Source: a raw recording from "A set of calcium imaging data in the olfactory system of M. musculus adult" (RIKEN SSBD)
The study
The authors use in vivo two-photon GCaMP imaging in adult mice to compare activity during nasal airflow (natural breathing, artificial sniffing or continuous flow) and during odors at several dilutions, in sensory neurons, their axon terminals in glomeruli, and mitral/tufted cells.

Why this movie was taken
It is one trial of a series comparing benzaldehyde and valeraldehyde under periodic or continuous airflow. Here the label is read as valeraldehyde 1:100 with continuous airflow; the odor itself may be pulsed. The target is olfactory bulb mitral/tufted cells, inferred to be their dendrites in glomeruli; the GCaMP variant is not recorded. Both panels show the same 509 x 24 µm strip, 0.66 µm per pixel before 3x enlargement. Top: fluorescence in gray, lightly smoothed. Bottom: dF/F against the mean of 47-52 s, blurred by 4 µm: black no change, red +30%, yellow +80%, white +150% or more, blue -25%, cyan -50%. The 207 frames are 0.106 s apart, each the mean of 3 scans, covering 47.0-68.8 s of a 76 s recording. Stimulus times are not recorded; odor onset near 54 s is inferred from other trials of the series. There is no motion or bleaching correction, so tissue shifts can also produce red and blue. The trial was not selected for its content and may be uneventful.

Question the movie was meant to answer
Does mitral/tufted calcium signal change around odor presentation under continuous airflow, and if so where, when and in which direction?

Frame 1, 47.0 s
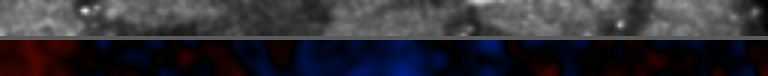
Mitral and tufted cells, the output neurons of the olfactory bulb, are resting before the expected odor, their calcium fluctuating modestly. Each typically sends an apical dendrite into one glomerulus, where axons of sensory neurons sharing one odorant receptor release glutamate onto it. Periglomerular and short-axon cells inhibit those axons and dendrites (PMC6565375), and granule cells inhibit the lateral dendrites deeper down, so an odor can raise calcium in some glomeruli and lower it in others. GCaMP reports the calcium that enters with spikes and synaptic drive, lagging and smoothing the electrical activity. Airflow itself contributes to resting glomerular activity in other work (PMC13116878), so continuous flow may already set a tonic level on which valeraldehyde acts.

The strip crosses several patches of labelled neuropil, probably glomerular dendritic tufts, separated by dim gaps that could be unlabelled cell bodies, vessels or the borders between glomeruli. The patch at one end sits about 6% above its own 47–52 s mean, while a broad central patch sits about 5% below. Such small regional differences fit spontaneous or airflow-driven activity that differs between glomeruli, but a single frame cannot exclude noise or tissue shift. None of this can be odor-evoked if onset is near 54 s.

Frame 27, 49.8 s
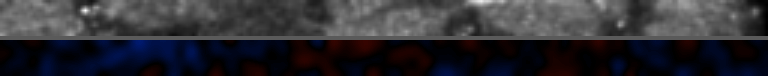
The mitral and tufted cells stay in their resting state, with calcium wavering around baseline and no lasting rise or fall in any glomerulus. The largest event is a brief central one: after its early dip, the central patch rises to about 12% above its mean at 47.5 s and is back within a few percent by 47.7 s. The end patch rises with it by about 8%, falls to about 6% below by 48.4 s, reaches 12% above at 49.3 s, and is near baseline now.

Patches do not always move together: at 48.8 s the central patch and its far neighbour dip by about 5% while the end patch stays slightly raised. This fits separate receptor inputs and local inhibition driving each tuft, with brief spike bursts or residual drive from airflow as possible sources. The larger changes span a whole patch, which pixel noise should not do, although none exceeds about 12%. The bright puncta and dark gaps hold their positions, which argues against sideways shifts but not small focus changes. Any odor response must outlast or exceed this flicker.

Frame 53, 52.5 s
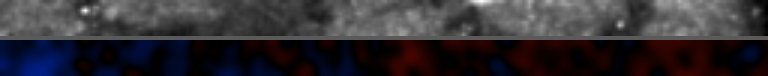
The mitral and tufted cells are still at rest, and each dendritic patch fluctuates as a unit. Calcium in the central patch falls up to about 8% below its mean at 50.2–50.6 s, then rises to about 7% above at 51.1–51.5 s, and both changes stop near the dim gap at its edge. The end patch follows its own course: it is about 11% below at 50.1 s, 8% above at 50.4 s while the central patch is still low, up with the central patch at 51.1 s, and about 7% below again now.

These changes reverse within a second or so and respect patch borders, although slight focus shifts could still contribute. In other work, sister cells of one glomerulus are synchronised by shared receptor-neuron input, gap junctions and glutamate spillover; that probably acts here, perhaps on top of airflow drive. With odor expected near 54 s, this looks spontaneous.

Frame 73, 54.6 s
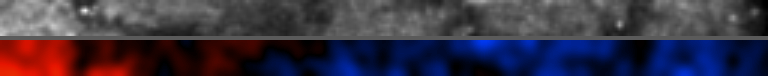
The first probable odor response begins: mitral and tufted dendrites in the end patch load with calcium, just after a brief shallow fall that most of the larger patches share. Until 54.3 s they wavered within about 10% of baseline. By 54.5 s the end patch and the two farther patches are about 10% below their means. Then, at 54.6 s, the end patch jumps to about 25% above and its neighbour to about 6%, while the central and farther patches stay 7–12% below.

The timing fits valeraldehyde exciting receptor neurons that feed the end glomerulus. The fall cannot simply be lateral inhibition from that glomerulus, because it appears one frame before the end tuft is excited and includes the end tuft itself. A short loss of tonic, airflow-driven input as the odor line switches would fit; this is a guess.

A structure beside a dim gap and one punctum also dim, so a slight focus shift may contribute to the fall. The rise is local to the end side and is the more secure change.

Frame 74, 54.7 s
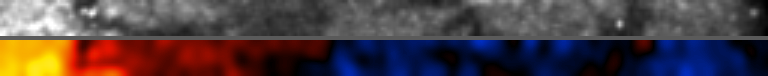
The mitral and tufted tufts of the end glomerulus are now being driven hard: their calcium climbs from about 25% above the mean to about 73% within one frame, far beyond any resting fluctuation. So fast a rise across the whole patch fits sister cells bursting together on shared receptor-neuron input, with calcium entering through voltage-gated channels and glutamate receptors faster than it is cleared.

The neighbouring neuropil strengthens more modestly, to about 15–25%, weakening toward the central patch. Part of the gap between it and the end patch stays dimmer than either side, so this is probably a separate, weaker input rather than only glare or scattered light from the end patch.

Central and farther tufts stay 5–11% below their mean but no deeper as the end tuft surges. A focus shift alone would not produce the local rise, and the shallow drop shows no growth that would point to inhibition recruited by the end tuft.

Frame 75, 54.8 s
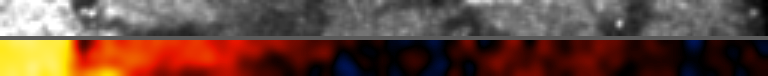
The odor-driven excitation is now recruiting the neighbouring tuft as well: its mitral and tufted dendrites climb from about 17% to 35% above their mean, while the end glomerulus rises from about 73% to 100%. The neighbour's rise is strongest beside the dim gap, where one spot at the strip's edge reaches about 80%, and it fades toward the central patch. Part of the gap still lags both sides, so the neighbour probably receives its own, weaker or later receptor input, although the end glomerulus could also curve around beneath the strip.

The central tufts return to baseline, one farther patch rises to about 10% above and the farthest reaches baseline, all within one frame. The drop has therefore lasted only about 0.3 s. That is not too quick for neural calcium, because the end tuft itself changes by tens of percent per frame. A brief loss of tonic drive and a brief focus shift both remain possible, while lateral inhibition growing with the end tuft's burst is not supported.

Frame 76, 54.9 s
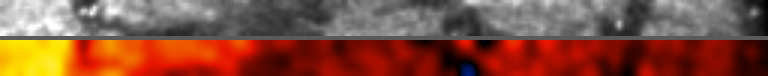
The end glomerulus has passed its first peak while the excitation reaches well beyond it: its tuft calcium falls from about 100% to 80% above the mean, as central and farther tufts rise together from near baseline or a little above to about 15–22%. The neighbour reaches roughly 40%, its highest so far, one frame after the end tuft peaked.

The dim gap between the central and farther patches rises less, with one spot below baseline, so the increase follows labelled neuropil rather than scattered light. The sequence of end, neighbour, then central and farther tufts over about 0.3 s would fit receptor inputs of different strength reaching these cells with different latencies. Glomeruli driven by one inhalation of odor differ in onset latency in other work (PMC8059884); excitatory spread through external tufted cells is a further guess.

Tissue returning to focus could supply part of the rise in the far patches, but at 15–22% it already exceeds the resting fluctuations, which stayed within about 12%. Persistence would settle it.

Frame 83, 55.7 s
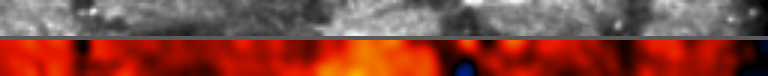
The end glomerulus begins to burst repeatedly rather than hold a steady response. Its mitral and tufted dendrites fall from 80% to about 53% above the mean at 55.0 s, surge again to about 100% at 55.4 s, and empty to about 31% now. The two peaks, at 54.8 and 55.4 s, are roughly 0.55–0.6 s apart.

The central tufts rise to about 30% at 55.0 s, hold at 23–33%, then reach about 43% now, with over 50% in places, stopping at the patch's edge. They peak in the end tuft's trough, which would fit slower receptor input to the central glomerulus, or release from inhibition when the end tuft falls silent; two cycles cannot separate these. The first trough needs neither adaptation nor tissue movement to explain it, because the tuft recovers fully on the next surge, although the tissue is starting to shift slightly.

The neighbour pulses between about 25% and 31%, then sinks to 19%, while the farther tufts hold at 16–26%. Their persistence for 0.8 s makes the widespread rise probably odor-linked, and no whole glomerulus is suppressed below baseline.

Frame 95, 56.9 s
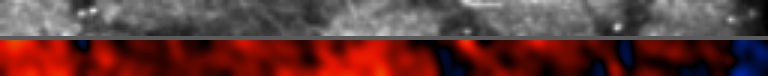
The end glomerulus keeps cycling. Its mitral and tufted tufts surge from about 31% to 90% above the mean at 56.0 s, fall to about 21% by 56.3 s, surge again to 76% at 56.6 s, and return to about 27% now. The cycle lasts about 0.6 s and its peaks are getting smaller, which fits some adaptation at each cycle.

Central tufts peak near the end patch's troughs, at about 43% at 55.7 s and 36% at 56.2 s, but only weakly near 56.8 s. The neighbour pulses too, between about 11% and 28%, with peaks near or just after those of the end tuft. Glomeruli that share a rhythm but differ in delay would fit different input latencies or added inhibition. Pulsed odor is the likeliest pacemaker: breathing or flow pulses should also have moved these tufts before the odor, yet no 0.6 s rhythm stood out then.

The tissue is creeping, by about half a micrometre so far, but too slowly to produce the fast, patch-limited surges. Farther tufts sink towards 6–10%, suggesting their weak response is waning. The below-baseline spots lie mostly in dim gaps and margins, so they are poor evidence of inhibition.

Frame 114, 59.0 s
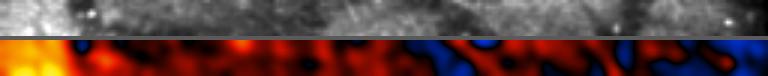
The end glomerulus keeps bursting more than 4 s after its first surge, so sustained receptor adaptation has not silenced it. Its mitral and tufted dendrites peak at about 75–80% above their mean at 57.2, 57.8 and 58.3 s, with troughs of 16–19% between, and reach a smaller peak of about 66% now. Each peak remains below the 100% of the first two, which fits partial adaptation or growing inhibition.

The central tufts repeat the opposite phase: they average about 35% at 57.5 s, 15% at 58.3 s, 25% at 58.6 s and 9% now, with brighter parts near 40%. Different input latencies or alternating inhibition could explain the phases; pulsed odor remains the likeliest pacemaker.

The neighbour pulses at the same period between about 7% and 22%, roughly 0.1 s behind the end tuft. Light scattered from the end patch would arrive without delay, so this supports a separate, later input. Farther tufts rise with some cycles but sink towards baseline, the farthest fastest. The puncta beside the end patch have been shifting slowly since the odor response began, so displaced tissue could contribute to that sinking as much as waning drive.

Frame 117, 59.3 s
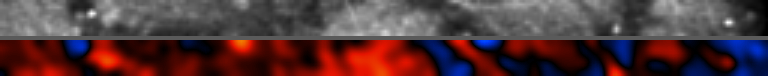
The end glomerulus drops into its deepest trough since the response began, as the central one takes its turn. Mitral and tufted dendrites at the end slip from about 66% above their mean to 59% at 59.1 s, then fall to 30% at 59.2 s and about 12% now. Central tufts rise from about 9% to 20%, mainly between 59.1 and 59.2 s, during the steep part of that fall, so neither clearly leads at this frame rate.

Excitation at the end is therefore nearly emptied between bursts, with little tonic calcium left over. Synchronous loss of receptor input or a wave of periglomerular inhibition could stop the sister cells together. Falls of about 30 points per frame have recurred in almost every cycle while nearby puncta stay put, so the steepness belongs to the rhythm and needs no sudden movement. The neighbour peaks at about 16% at 59.1–59.2 s, slightly after the end tuft, then eases to 9%, while farther tufts hover within a few percent of baseline or just above it. The strongest rhythm remains confined to the end patch.

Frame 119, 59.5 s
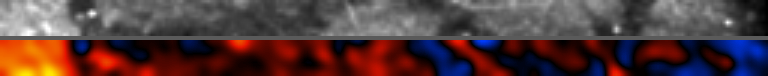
The end glomerulus fires its next burst after barely 0.1–0.2 s in the trough, so the deep drop at 59.3 s was a pause in the rhythm and not the end of the response. Its mitral and tufted dendrites reload from about 12% to 25% above their mean at 59.4 s, then reach about 52% across the patch now, somewhat higher along one edge of the strip. A slow start followed by a patch-wide surge would fit sister cells being recruited together as shared receptor input builds, or being released from periglomerular inhibition.

The central tufts ease from about 20% to 15%, then to 9% during the steep part of that surge, again without a clear leader. Inhibition from the end glomerulus could contribute, but a common pacemaker with different latencies fits equally well. The neighbour is at the bottom of its own swing, at 6–8%, not yet following the end tuft's rise, and the farther tufts barely change. The puncta beside the gap stay put, so whole-field movement is an unlikely cause.

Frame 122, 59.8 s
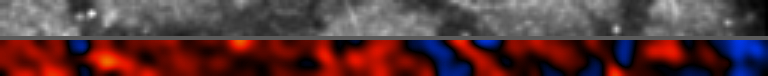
The end glomerulus completes another burst and falls again, about 0.5–0.6 s after the previous trough. Its mitral and tufted dendrites peak at roughly 63% above their mean at 59.6 s, ease to about 45% at 59.7 s, then drop to about 18% now.

This decline starts while the central tufts are at their lowest, near 4–7%; they reach only about 13% during the final steep fall. Central excitation is therefore unlikely to have triggered the end's decline here, which fits better with fading receptor input or local periglomerular inhibition. The central rise could be release from inhibition or its own later input.

The neighbour rises to about 20% at 59.7 s, one frame after the end tuft's peak, and the nearer of the farther patches reaches about 14% in the same frame. Both join the rhythm beyond resting fluctuation, weakly and late. A common, pulsed odor input reaching each glomerulus with its own delay would fit this well. Residual breathing is a weaker candidate, because before the odor no such rhythm was seen in any tuft. Puncta beside the end patch hold position during the fall.

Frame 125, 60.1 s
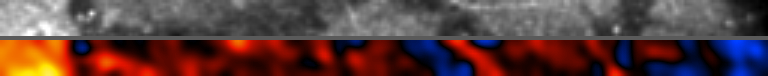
The end glomerulus empties almost completely and then fires again, so its excitation is a train of separate bursts with little tonic calcium between them. Its mitral and tufted dendrites slip from about 18% above their mean to about 6% at 59.9 s, the deepest trough so far, then reload to about 34% at 60.0 s and 59% now. Troughs at 59.3 and 59.9 s keep the period near 0.6 s, which fits a regular external pacemaker such as pulsed odor.

The patch loads as one, with no part clearly first, although the strip's edge stays about 10–20 points higher. That fits sister dendrites driven by shared input, with somewhat stronger drive or a small contribution from displaced tissue along that edge.

The central tufts average about 15% at 59.9 s, up to 30% in their brightest part, then fall to about 5% as the end reloads, repeating the opposite phase. The neighbour falls to 6–7% at 59.9–60.0 s and returns to 14% now, following the end tuft with a short delay. The nearer far patch joins this swing faintly, between about 2% and 9%, while the farthest hovers at baseline.

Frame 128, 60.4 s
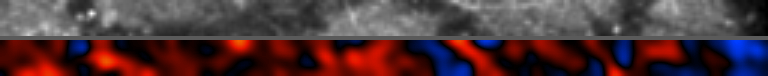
The end glomerulus finishes another burst and empties again. Its mitral and tufted dendrites hold at about 60% above their mean through 60.2 s, then fall to about 38% at 60.3 s and 13% now, about 0.5 s after the last trough. The short plateau suggests calcium entry briefly balances clearance until the drive stops, through fading receptor input or periglomerular inhibition. The strip's edge remains higher, at about 20%, as it was throughout the cycle, so this is a difference in strength or tissue position rather than a part that empties late.

The central tufts are lowest, near 4–5%, during the plateau, then climb to about 9% and 12% as the end falls, with their brightest part near 25%. This timing fits release from inhibition or a later input of their own equally well.

The neighbour peaks at about 18% at 60.2 s and eases to 9% now, again part of the rhythm, with the nearer far tuft following more weakly. Paired rises and falls along the central gap ignore the rhythm, so they probably reflect slow tissue displacement, not inhibition.

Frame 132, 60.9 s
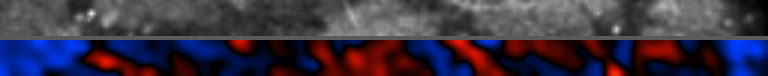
The end glomerulus misses its next burst and drops below its pre-odor level, so the rhythmic excitation has probably stopped after ten bursts. Its mitral and tufted dendrites fall from about 13% above their mean to baseline at 60.5 s, 12% below at 60.6 s and about 17% below by 60.8 s, where they level off. At the 0.6 s period, the next burst should have peaked near 60.8 s. Valeraldehyde delivery ending about 6 s after onset would explain this, though one missed cycle cannot prove it.

The undershoot suggests that tonic, perhaps airflow-driven, firing is now reduced by receptor fatigue, lingering periglomerular inhibition or the cells' own after-hyperpolarisation. The tissue has crept since the odor response began, but the fall happens within three frames while nearby puncta stay put, so movement is an unlikely main cause.

The central tufts hold near 11–13%, then ease to about 6% at 60.9 s; without an end burst, their usual steep fall is absent. The neighbour slips only about 2% below baseline, much less than the end patch.

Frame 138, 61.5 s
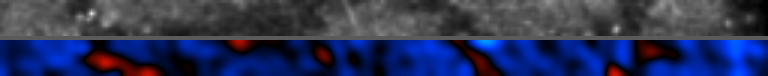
The odor response has now wound down along the strip, and most mitral and tufted tufts sit slightly below their pre-odor calcium. The end glomerulus fires no burst as a second cycle begins to pass, which strengthens the case that its rhythmic drive has stopped. Its tufts stay 16–20% below baseline and only begin to ease, to about 12% below, at 61.5 s.

The central tufts decay smoothly from about 6% above baseline to 11% below over 0.6 s, with no end burst to push them down. Inhibition from that burst is therefore not needed for this fall; calcium clearance after input ceases would suffice, though not for the undershoot.

Farther tufts sink in parallel to about 11–12% below, while the neighbour stays within about 7% of baseline. A shared loss of tonic, perhaps airflow-driven, input or lingering inhibition would fit. Bleaching should not act this quickly. Landmarks move little during this fall, although the tissue now sits about 1.5 µm from its pre-odor position; the persistent bright-edge streaks near gaps probably mark that displacement, not continuing activity.

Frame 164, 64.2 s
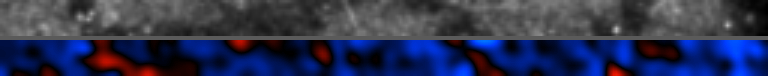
The mitral and tufted tufts stay quiet after the odor response, with calcium mostly about 5–18% below the pre-odor level for nearly 3 s; only the neighbour stays close to baseline. No end-glomerulus burst appears over more than four former 0.6 s cycles, so the rhythm has stopped.

The end tufts ease to about 7% below at 61.6 s, sink again to 18% below near 62.5 s, almost touch baseline briefly at 63.6 s, fall back to 16% below, and are about 6% below now. They waver rather than recover. Central tufts lift to about 5% below at 61.8 s, then stay 10–15% below.

Weakly excited farther tufts share the drop, which makes after-hyperpolarisation from intense bursting a poor sole explanation. Reduced tonic receptor input or prolonged inhibition fits better, though neither is seen; in other work, suppressed mitral/tufted calcium nearly always came with less glutamate input (PMC8059884). The tissue remains about 1.5 µm from its baseline position, which accounts for the fixed streaks along the gaps and may add to the undershoot. It is unlikely to be the whole cause, because a benzaldehyde trial of this series with a similar shift shows no such drop across the tufts.

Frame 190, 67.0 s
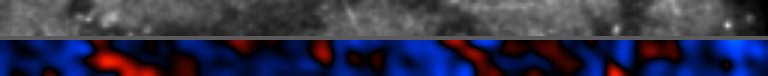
The mitral and tufted tufts are slowly regaining their pre-odor calcium, unevenly and without any new odor-like burst. The end tuft's rise at 64.2 s did not persist: it falls to about 17% below baseline by 64.7 s, wavers between 9% and 16% below, nearly touches baseline at 66.6 s and is about 7% below again now.

The nearer of the farther tufts recovers from 4–10% below at 65.9–66.0 s to about 5% above at 66.7 s and sits at baseline now. The farthest touches baseline only briefly at 66.5 s and is about 6% below again. Central tufts remain 10–15% below until 66.1 s, then ease to 5–9% below. The neighbour, never far from baseline, lifts to about 7% above at 66.7 s. Tonic receptor drive returning, or inhibition lifting, at different rates in each glomerulus would fit, though all of this lies within resting flicker.

Bleaching cannot reverse like this, so it is a weak explanation for the undershoot. The brief lift at 66.5–66.7 s is shared by most patches, which suggests common airflow-linked drive or a slight focus change; the fixed streaks along the gaps still indicate displaced tissue.

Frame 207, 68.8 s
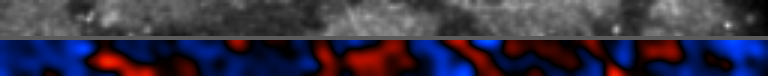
The mitral and tufted tufts have returned to spontaneous fluctuation, with no odor-like burst but no full recovery everywhere either. The end tuft rises just above baseline at 67.3 s, falls to about 14% below by 68.1 s, nears baseline at 68.5 s and dips again. Residual inhibition or reduced tonic receptor drive could hold it low, with some contribution from displaced tissue.

The central tufts stay below baseline, about 12% below at 68.6 s, then climb within two frames to about 4% above on average and 15–20% in the core of the patch at 68.8 s. Steady landmarks and a quiet neighbour favour synchronous sister-cell activity, like the pre-odor fluctuations, but this last frame cannot show persistence. Farther tufts waver around or a few percent below baseline, maintaining their partial recovery.

Overall, the probable odor response was a train of ten excitatory bursts from 54.6 to about 60.4 s, strongest in the end glomerulus, following it by about 0.1 s in the neighbour, and opposite in phase and weaker centrally. A shallow undershoot came after it, probably neural in part, with tissue displacement adding an uncertain share.

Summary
Mitral and tufted cells collect receptor-neuron input in glomerular dendritic tufts, where local inhibition shapes their firing; GCaMP follows the resulting calcium, with a lag. From 47.0 to 54.3 s, the tufts fluctuated within about 12% of baseline, often patch by patch. A shared dip of about 10% appeared at 54.5 s in the end and farther tufts; then the end tuft began to load at 54.6 s and reached about 100% by 54.8 s. Its neighbour reached about 40%, and central and farther tufts rose more weakly from 54.8–54.9 s.

The end tuft fired ten bursts, one every 0.6 s, with peaks declining from about 100% to 60% and troughs deepening to near baseline. The neighbour followed about 0.1 s later. Central tufts, averaging about 5–45%, mostly peaked in the end tuft's troughs. The burst due near 60.8 s was absent. Most tufts then fell about 10–20% below baseline and recovered unevenly until 68.8 s. The tissue also crept by about 1.5 µm between about 55 and 61 s and stayed there.

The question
Mostly yes. Mitral/tufted calcium changes, and the main direction is up. The end glomerulus rises first and most (54.6–54.8 s), its neighbour slightly later and more weakly, and the central glomerulus later still, in opposite phase (for example 55.7, 57.5 and 59.3 s). Farther tufts rise to 20–26%, beyond resting fluctuation, then decay towards baseline over about 3–5 s. Excitation ends by about 60.4 s in the end tuft, followed by a shallow fall. No glomerulus falls clearly below baseline during the bursts, apart from the brief dip at onset.

The response and its rhythm recur in a second trial with the same settings, but stimulus times are unrecorded and no blank was examined, so the link to valeraldehyde is strong rather than proven. Before the odor, continuous airflow left no clear 0.6 s rhythm (about 2% in the end tuft), whereas periodic airflow in another trial swung the same tuft by about 22% either way. So continuous flow removes the sniff-locked signal, and the odor alone restores a rhythm.

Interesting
1. The end glomerulus bursts every 0.6 s, ten times, under nominally continuous airflow. This matches the series' artificial-sniff period and starts and stops with the odor response, so pulsed odor is the likeliest pacemaker; residual breathing should also have shown before the odor. I am confident of the rhythm and fairly confident of its source. Recording valve and respiration signals, and trying steady odor, would confirm it.

2. The central tuft peaks about 0.26 s after the end tuft, near the opposite phase. This delay recurs in the second valeraldehyde trial but shrinks to about 0.05 s with benzaldehyde, so it depends on the odor and is not a fixed alternation between the two glomeruli. Odor-specific input latency fits, as glutamate input timing varies with odor and glomerulus in other work (PMC8059884); odor-specific inhibition remains possible. Faster imaging of receptor axons, with local GABA-receptor block, would separate them.

3. After the response, even weakly excited tufts fall below baseline for seconds. A similar fall follows valeraldehyde in a trial with much less tissue shift, and is absent across the tufts in a benzaldehyde trial with a similar shift, so it is probably partly neural. Reduced tonic airflow drive or lingering inhibition could cause it. Motion-corrected imaging with a calcium-insensitive marker, blank trials and airflow on or off would test this.

